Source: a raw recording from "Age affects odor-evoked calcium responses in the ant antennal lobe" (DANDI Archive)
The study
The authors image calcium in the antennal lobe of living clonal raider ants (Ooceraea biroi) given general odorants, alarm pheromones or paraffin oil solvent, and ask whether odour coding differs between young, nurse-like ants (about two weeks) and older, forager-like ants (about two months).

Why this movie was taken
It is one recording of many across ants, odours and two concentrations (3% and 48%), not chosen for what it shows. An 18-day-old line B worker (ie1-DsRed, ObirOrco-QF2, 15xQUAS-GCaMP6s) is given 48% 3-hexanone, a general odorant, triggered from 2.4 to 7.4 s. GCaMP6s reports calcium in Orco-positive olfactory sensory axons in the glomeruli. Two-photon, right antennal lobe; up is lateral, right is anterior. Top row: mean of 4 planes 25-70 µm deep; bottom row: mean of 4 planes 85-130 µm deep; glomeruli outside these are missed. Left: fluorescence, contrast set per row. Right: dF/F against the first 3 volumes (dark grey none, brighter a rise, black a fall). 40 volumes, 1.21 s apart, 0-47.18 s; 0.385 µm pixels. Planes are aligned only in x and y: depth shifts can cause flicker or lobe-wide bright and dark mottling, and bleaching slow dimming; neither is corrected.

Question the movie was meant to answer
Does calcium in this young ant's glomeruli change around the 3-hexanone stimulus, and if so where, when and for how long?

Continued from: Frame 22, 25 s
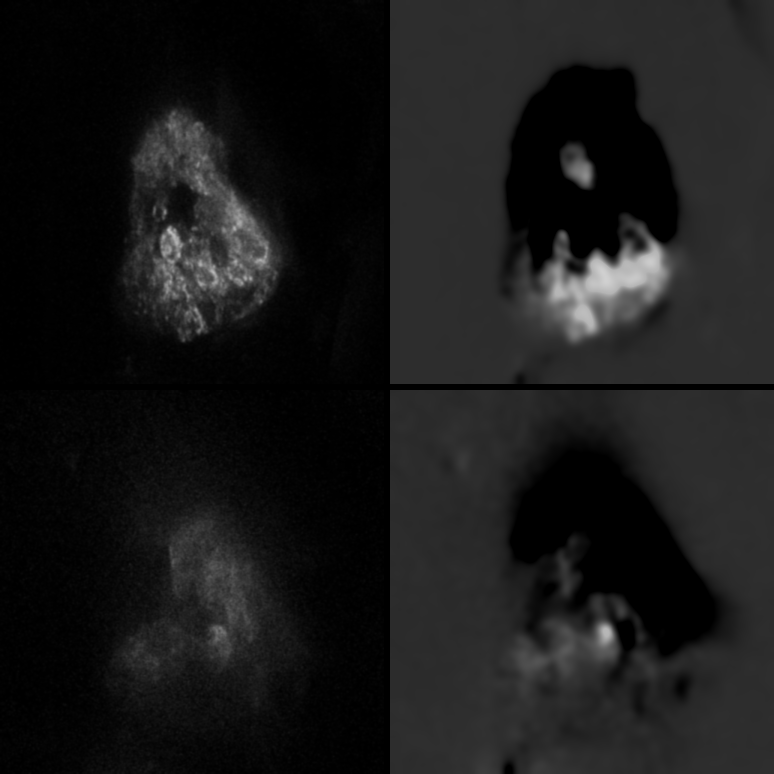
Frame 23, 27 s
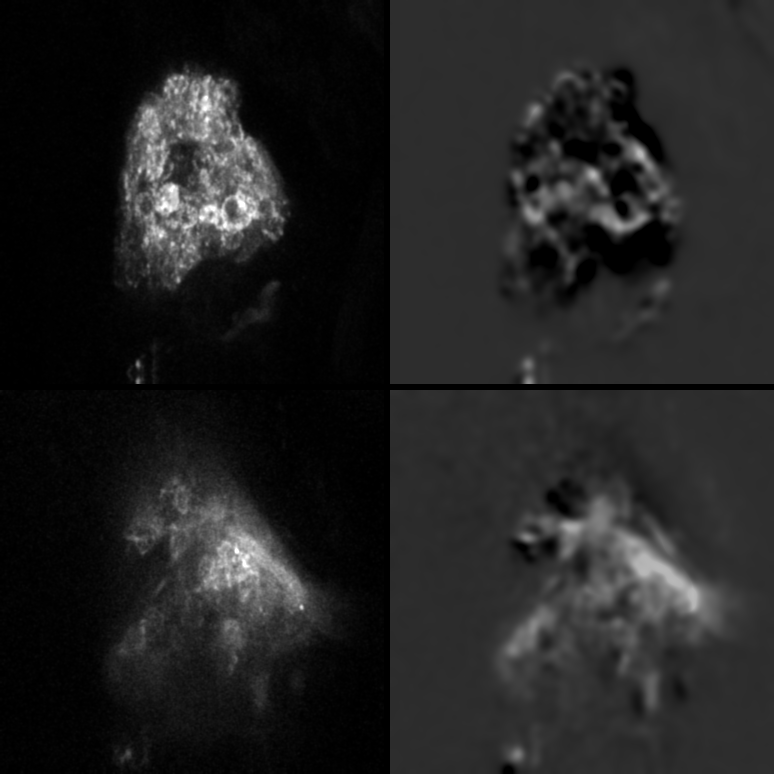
The antennal lobe has sprung back from its lurch within one volume, so the sensory axons had neither emptied of calcium at 25 s nor been lost. The familiar bright glomerulus and the axon-free gap return laterally together, the fibre-like structure medial to the superficial cluster reappears, and the deep lateral glomeruli and anterior band refill. Such a fast, reversible excursion would fit a brief muscle contraction. The bright glomerulus, hollow at 25 s, is filled again, which supports my idea that its rim and middle were sectioned at different depths.

The return is inexact: glomerulus-sized bright and dark spots pepper the superficial dF/F, and the lateral glomeruli carry paired rims. In the deep slab the strongest rise follows the anterior edge as a straight streak, probably displaced axon bundles, while the brightest central terminals are only about 10% above rest.

The superficial cluster again has the streaky look of 23 s, yet the patch beside the lateral glomeruli has fallen from about 50% to 25% above rest and the posteromedial terminals from about 45% to 30%. About 19 s after the trigger ended, this looks like the tail of the 3-hexanone response.

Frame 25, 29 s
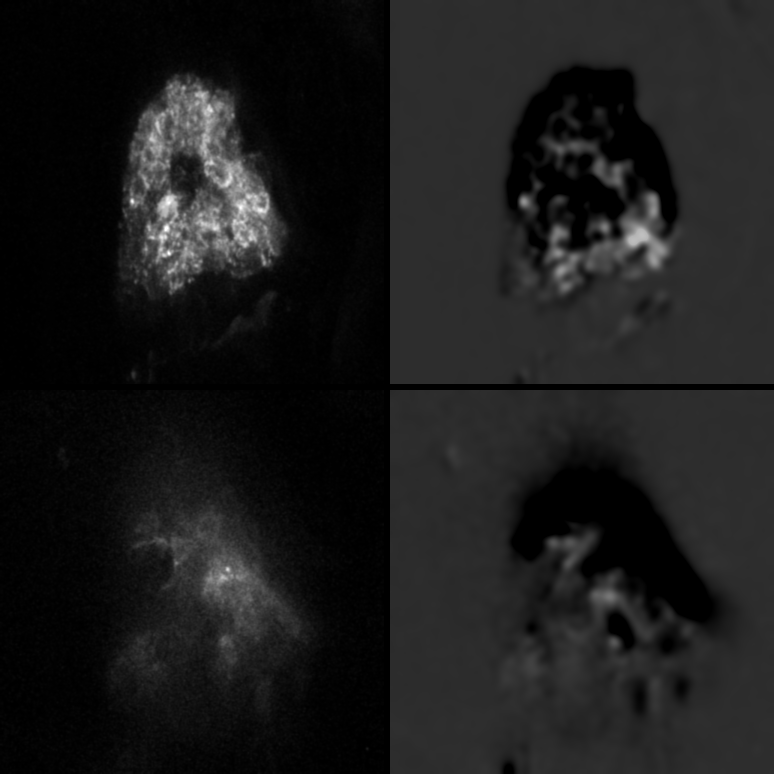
The antennal lobe has probably jumped toward the objective again, so sensory axons need not have lost calcium for the deep slab to collapse within one volume. At 28 s it was still settling, with the anterior streak broadening and the lateral glomeruli in place, and the central terminals were back near rest; the patch beside the lateral glomeruli and the posteromedial terminals were only about 20% above it. The lateral glomeruli then give way to a thin arched strand, the anterior band falls below baseline, and the superficial cluster turns streaky as its anteromedial edge flips to raised. The bright glomerulus and axon-free gap shrink and slide only about 2-5 µm, so this is mainly a depth change like that at 19 s, unlike the lurch at 25 s.

The likeness to 19 s is informative. In that displaced volume the patch and the posteromedial terminals were 40-50% above rest; in this one they are 10-20% below. Similar superficial outlines make position a poor explanation for the whole difference, so their residual calcium has probably gone, with bleaching taking a smaller share.

Excursions at uneven intervals fit sporadic muscle contraction better than steady pumping, although sampling every 1.21 s could disguise a faster rhythm.

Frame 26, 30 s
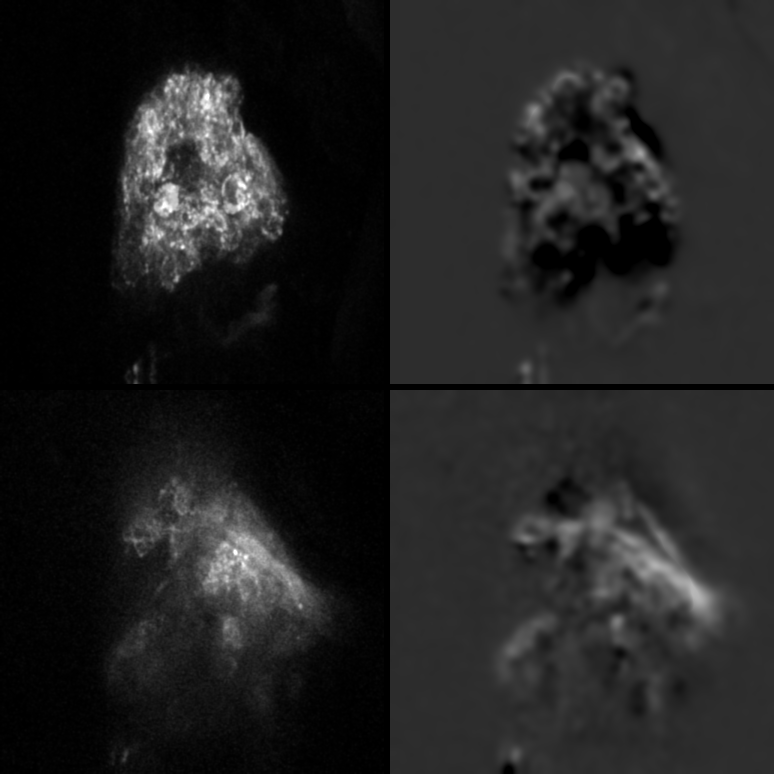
The antennal lobe has probably dropped back from the objective, returning sensory axons to the deep slab rather than reloading them with calcium 23 s after the trigger ended. Within one volume the arched strand gives way to the lateral glomeruli, and the anterior band refills. Superficially, the familiar bright glomerulus regains its size and the anteromedial edge flips back to lowered. The displacement at 29 s was therefore as brief as those at 1 and 19 s, which fits a short muscle contraction.

The strongest deep rise in dF/F lies in straight streaks that converge toward the anterior end of the band. This strengthens the tract reading: they are probably axon bundles, shifted relative to the baseline. The lateral glomeruli carry paired bright and dark areas, showing that realignment is incomplete.

The terminals that responded are nearly back to rest. The central group is within a few percent of its pre-odour level, and the patch beside the lateral glomeruli and the posteromedial terminals are only 10-15% above it, having fallen a little further since 28 s. The 3-hexanone response is therefore largely over.

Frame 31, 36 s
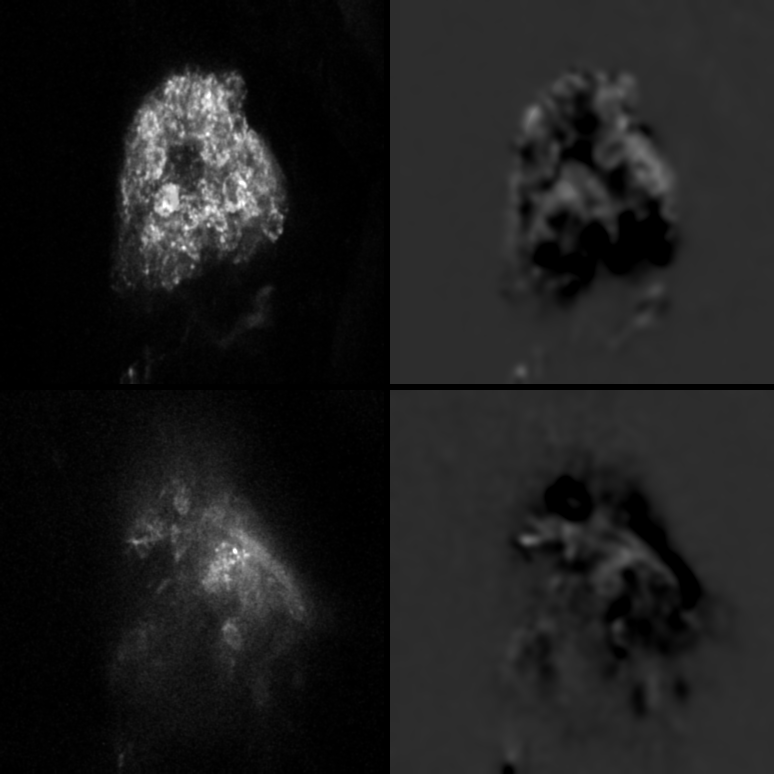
The sensory axons probably have not lost their calcium abruptly at 36 s; the deep part of the lobe has shifted again, about 29 s after the trigger ended. From 30 to 35 s the deep terminals settle at or slightly below their pre-odour level. The posteromedial patch fades by 33 s, the terminals medial to the band slip below baseline, and the anterior band, whose streaks keep rearranging, is no brighter than at rest before the odour; it still reads as raised only because the baseline includes the displaced volume at 1 s. The last of the odour-evoked calcium has probably cleared, with some bleaching, although a central-medial glomerulus sharpens into a rounder outline, so slow depth drift may contribute.

Within the last volume the anterior edge retracts and the band falls well below baseline, while the lateral glomeruli dim but stay in place. The superficial mosaic barely changes, as at 22 s, so tilt or movement between sampling the slabs fits better than the whole-lobe jumps at 19 and 29 s.

One lateral glomerulus reads evenly raised at 35 s, but its own brightness is still slightly below the pre-odour level, so this is the same baseline effect and not a calcium event.

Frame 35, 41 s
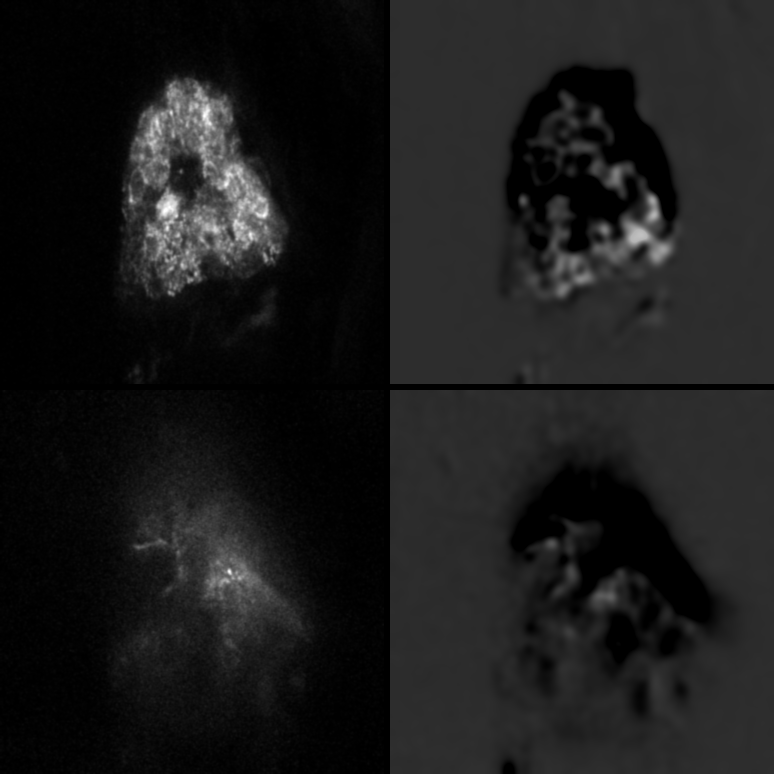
The antennal lobe has probably made two more excursions toward the objective, so the sensory axons have not twice emptied and refilled with calcium, some 30-34 s after the trigger ended. At 38 s the superficial cluster narrows, turns streaky and its anteromedial edge flips to raised. By 39 s it has sprung back, and the deep anterior band refills as straight, converging streaks that again look like axon bundles. At 41 s the jump is fuller: the lateral glomeruli give way to the thin strand seen at 29 s, and the band falls far below baseline.

The deep shift at 36 s may have been the leading part of the 38 s excursion, caught before the superficial planes moved. Between jumps, the superficial dF/F pattern at 39 and 40 s nearly repeats that at 36 s, as position rather than changing calcium would dictate. The posteromedial terminals and the patch beside the lateral glomeruli sit 10-25% below their pre-odour level, much as the superficial mosaic does, so bleaching is the simplest reason. A lateral glomerulus reads evenly raised at 40 s, as at 35 s, but it too is slightly dimmer than before the odour; the mixed baseline makes it look bright, so no spontaneous calcium event is shown.

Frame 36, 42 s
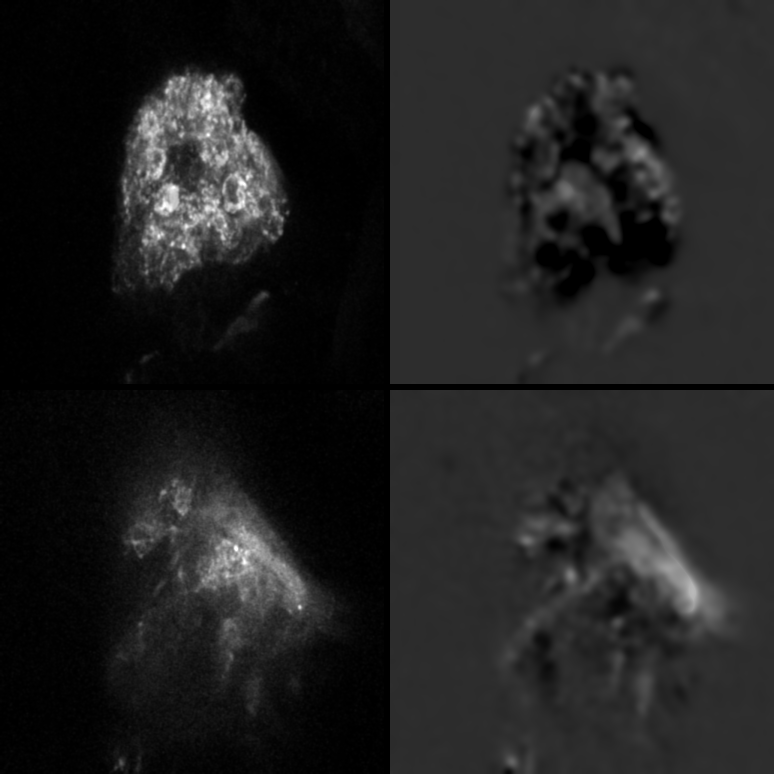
The antennal lobe has probably dropped back from the objective again, restoring sensory axons to the deep slab rather than recharging them with calcium about 35 s after the trigger ended. Within one volume the thin strand gives way to the lateral glomeruli, and the anterior band swings from far below baseline to raised. Superficially, the anteromedial edge flips back to lowered and the fibre-like structure medial to the cluster sharpens, so both slabs moved together.

The strongest deep rise is again a straight streak along the anterior edge, brightest toward its anterior end, as it was after earlier returns. The band as a whole is within about 10% of its brightness at rest before the odour, so this late streak reflects axon bundles displaced against a mixed baseline rather than lasting 3-hexanone activity. The patch beside the lateral glomeruli and the posteromedial terminals, which rose most strongly earlier, are now slightly below their pre-odour level.

A superficial glomerulus anterior to the familiar bright one now shows a clear bright rim and dim centre. This fits rim-ending axons, but it appears as the lobe returns, so my 25 s link between hollow glomeruli and a raised lobe was too narrow.

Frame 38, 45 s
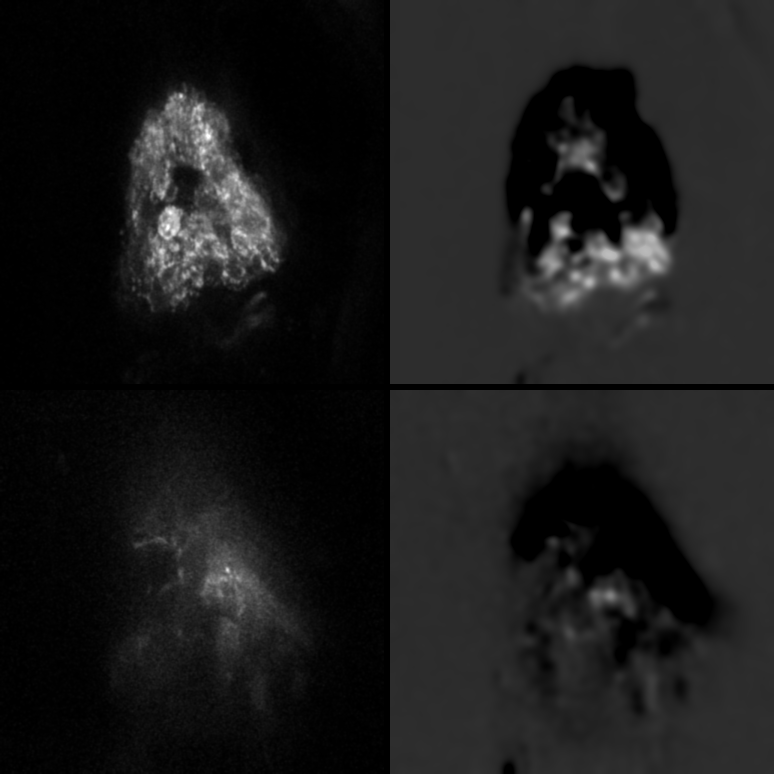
The antennal lobe has probably lurched toward the objective and medially, so the sensory axons need not have lost calcium for dF/F to collapse about 37 s after the trigger ended. At 44 s both slabs were nearly still. Within one volume the familiar bright glomerulus and the axon-free gap slide about 7-9 µm medially together, and dF/F rises along the advancing medial margin and at the gap's old site. Deep down, the thin arched strand replaces the lateral glomeruli and the anterior band falls far below baseline. This closely repeats the pre-odour displacement at 1 s, and combines a weaker form of the slide of 25 s with the depth change of 29 and 41 s, so these are probably stronger and weaker versions of one movement, perhaps a body muscle contraction. Its presence before the odour argues against a reaction to 3-hexanone.

At 44 s the more posterior lateral glomerulus again reads fairly evenly raised, but it is no brighter than before the odour, so this reflects the mixed baseline and not spontaneous calcium. The terminals that responded earlier are at or below their pre-odour level, and there is no late 3-hexanone response.

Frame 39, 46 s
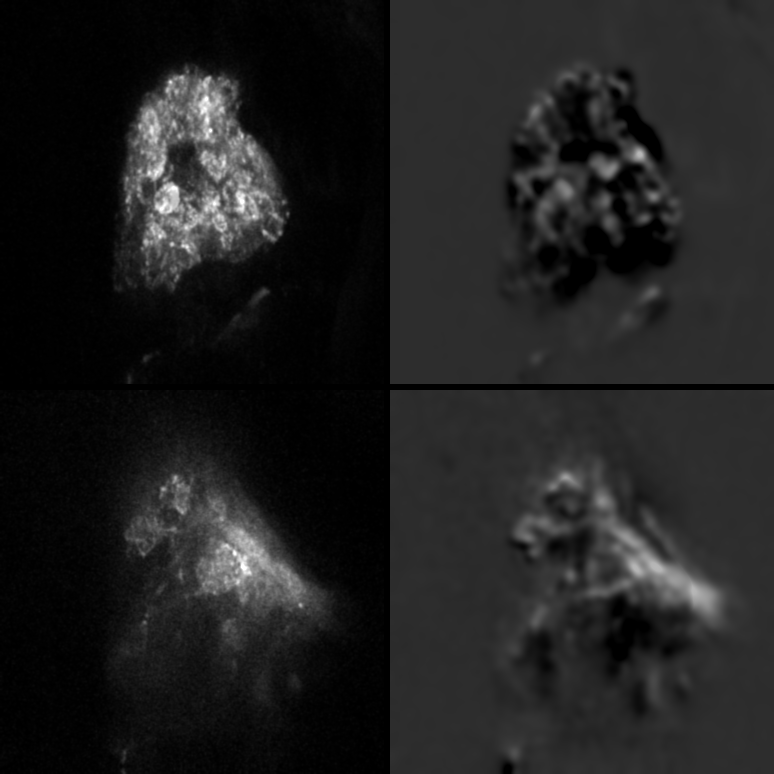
The antennal lobe has sprung back from its lurch within one volume, so the sensory axons probably kept their calcium at 45 s. The familiar bright glomerulus and the axon-free gap slide laterally together, the fibre-like structure medial to the superficial cluster sharpens, and the lateral glomeruli replace the arched strand. Such a fast, whole-lobe recoil again fits brief muscle contraction and relaxation, although no muscle is visible.

The anterior band refills as straight streaks converging anteriorly, probably displaced axon bundles. The lateral glomeruli rise mainly along their lateral rims, beside darkened interiors, so they may have settled slightly lateral to their baseline position.

The lobe has come to rest with the streaky, mottled superficial look it had at 12 and 23 s, and the deep slab shows that the 3-hexanone response has gone. The large central glomerulus is clearly outlined, but the central group is within a few percent of its pre-odour level, against about 70% above it at 12 s and 35% at 23 s. The patch beside the lateral glomeruli and the posteromedial terminals, about 120% above rest at 12 s, are now 15-20% below it. Bleaching can account for the last shortfall but not for the whole fall.

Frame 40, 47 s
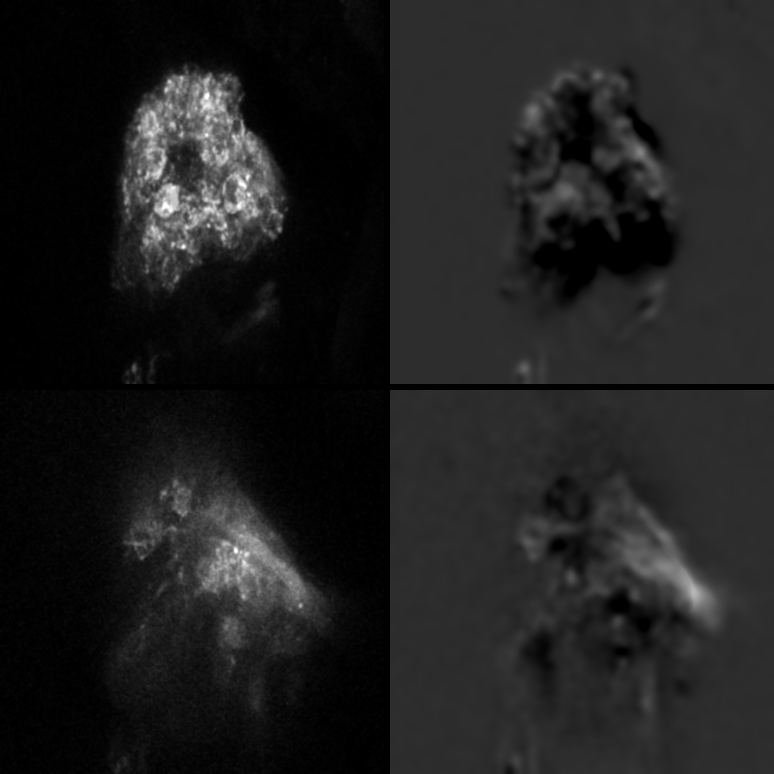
The antennal lobe is probably still settling after its lurch, and the sensory axons show no change that needs a new calcium signal some 40 s after the trigger ended. The familiar bright glomerulus stays put, but neighbouring superficial glomeruli become hollow rings and the medial fibre-like structure fades. In the deep slab, a medial glomerulus sharpens, as when the lobe rose at 1 and 11 s, so a slight rise is likely. The bright lateral rims disappear, supporting residual displacement at 46 s.

The anterior band reads as raised, strongest at its anterior end, but only against the mixed baseline: as a whole it is as bright as at rest before the odour. The other deep terminals and the superficial mosaic are 10-25% dimmer than at the start, as bleaching would leave them.

The response to 3-hexanone is therefore complete within the recording. It began about 5 s, peaked about 10 s, fell to half by about 18-20 s and was nearly gone by about 30 s. It was strongest in the central terminals, the patch beside the lateral glomeruli and the posteromedial terminals of the deep slab, with weaker recruitment along the posterior margin of the superficial mosaic. Individual glomeruli remain provisional because of the movement.

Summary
In this young worker, Orco-positive sensory axons form a dense superficial mosaic of glomeruli, with sparser glomeruli and a probable axon tract deeper. 3-Hexanone should open particular receptor channels, trigger spikes and load their terminals with calcium. Deep terminals brightened together from about 5 s, 2.4 s after the trigger, and peaked at about 10 s. The central group rose about 75% above its resting level, and the patch beside the lateral glomeruli and the posteromedial terminals about 150%. A lateral glomerulus stayed flat. Superficially the response was weak and local, about 65% along the posterior margin. The deep signal then declined slowly, to half by about 18-20 s and nearly to rest by about 30 s.

The lobe itself kept moving. Brief excursions, often lasting one volume, came before the odour (1 s) and later (about 11, 19, 25, 29, 38, 41 and 45 s), with medial slides of up to about 17 µm. Glomeruli vanished and returned together, so these were displacements rather than calcium emptying and refilling; muscle contraction is a likely but unseen cause. Smaller deep shifts, as at 22 and 36 s, also dimmed the anterior band. The straight anterior streaks late in the recording are probably displaced axon bundles, no brighter than before the odour.

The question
Yes. Calcium rises in the deep slab, in central, posteromedial and anterior terminals and the patch beside the lateral glomeruli, and weakly at the posterior superficial margin. It begins about 5 s, outlasts the trigger, peaks about 10 s and lasts some 20-25 s in all.

Movement does not explain it. Outlines held still during the rise. In similar positions, the patch and posteromedial terminals read about 120% above rest at 12 s, 45-50% at 23 s and below rest at 46 s; two displaced volumes, at 19 and 29 s, show the same loss. Bleaching of about 20% is too small. Another recording of this ant with the same odour brightens the same deep regions at the same time, more strongly, and two other young ants respond with a similar time course. The same ant given an alarm pheromone shows only about a tenth of this deep rise. No solvent trial was compared. Exact glomeruli and response sizes remain uncertain because of movement and the mixed-depth baseline.

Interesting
1. The lobe makes abrupt, irregular excursions, including one before the odour. They could reflect body muscle contractions or haemolymph pumping. Two other recordings of this ant lack them, so they come and go. I am confident of the movement, not its cause. Fast imaging with a calcium-insensitive fluorophore in the same axons, plus muscle recording, would test it.

2. Deep terminals keep gaining calcium for about 2 s beyond odour offset and lose it over 15-20 s. Lingering odour, prolonged firing or slow calcium clearance could explain this; GCaMP6s decay alone is unlikely, being much faster in other neurons. I am confident of the slow decay, not its cause. Paraffin oil trials, an odour-concentration sensor and antennal recordings would separate these.

3. Some superficial glomeruli appear as hollow rings at certain positions (25, 42 and 47 s). Sensory axons may end mainly in the rim, leaving the core to other neurites; in honeybees (PMC4148592) and hornets (PMC5469875) sensory axons end mainly in the outer rim. Confidence is moderate, because sectioning depth changes the appearance. High-resolution stacks of fixed lobes with synaptic and projection-neuron labels would test it.

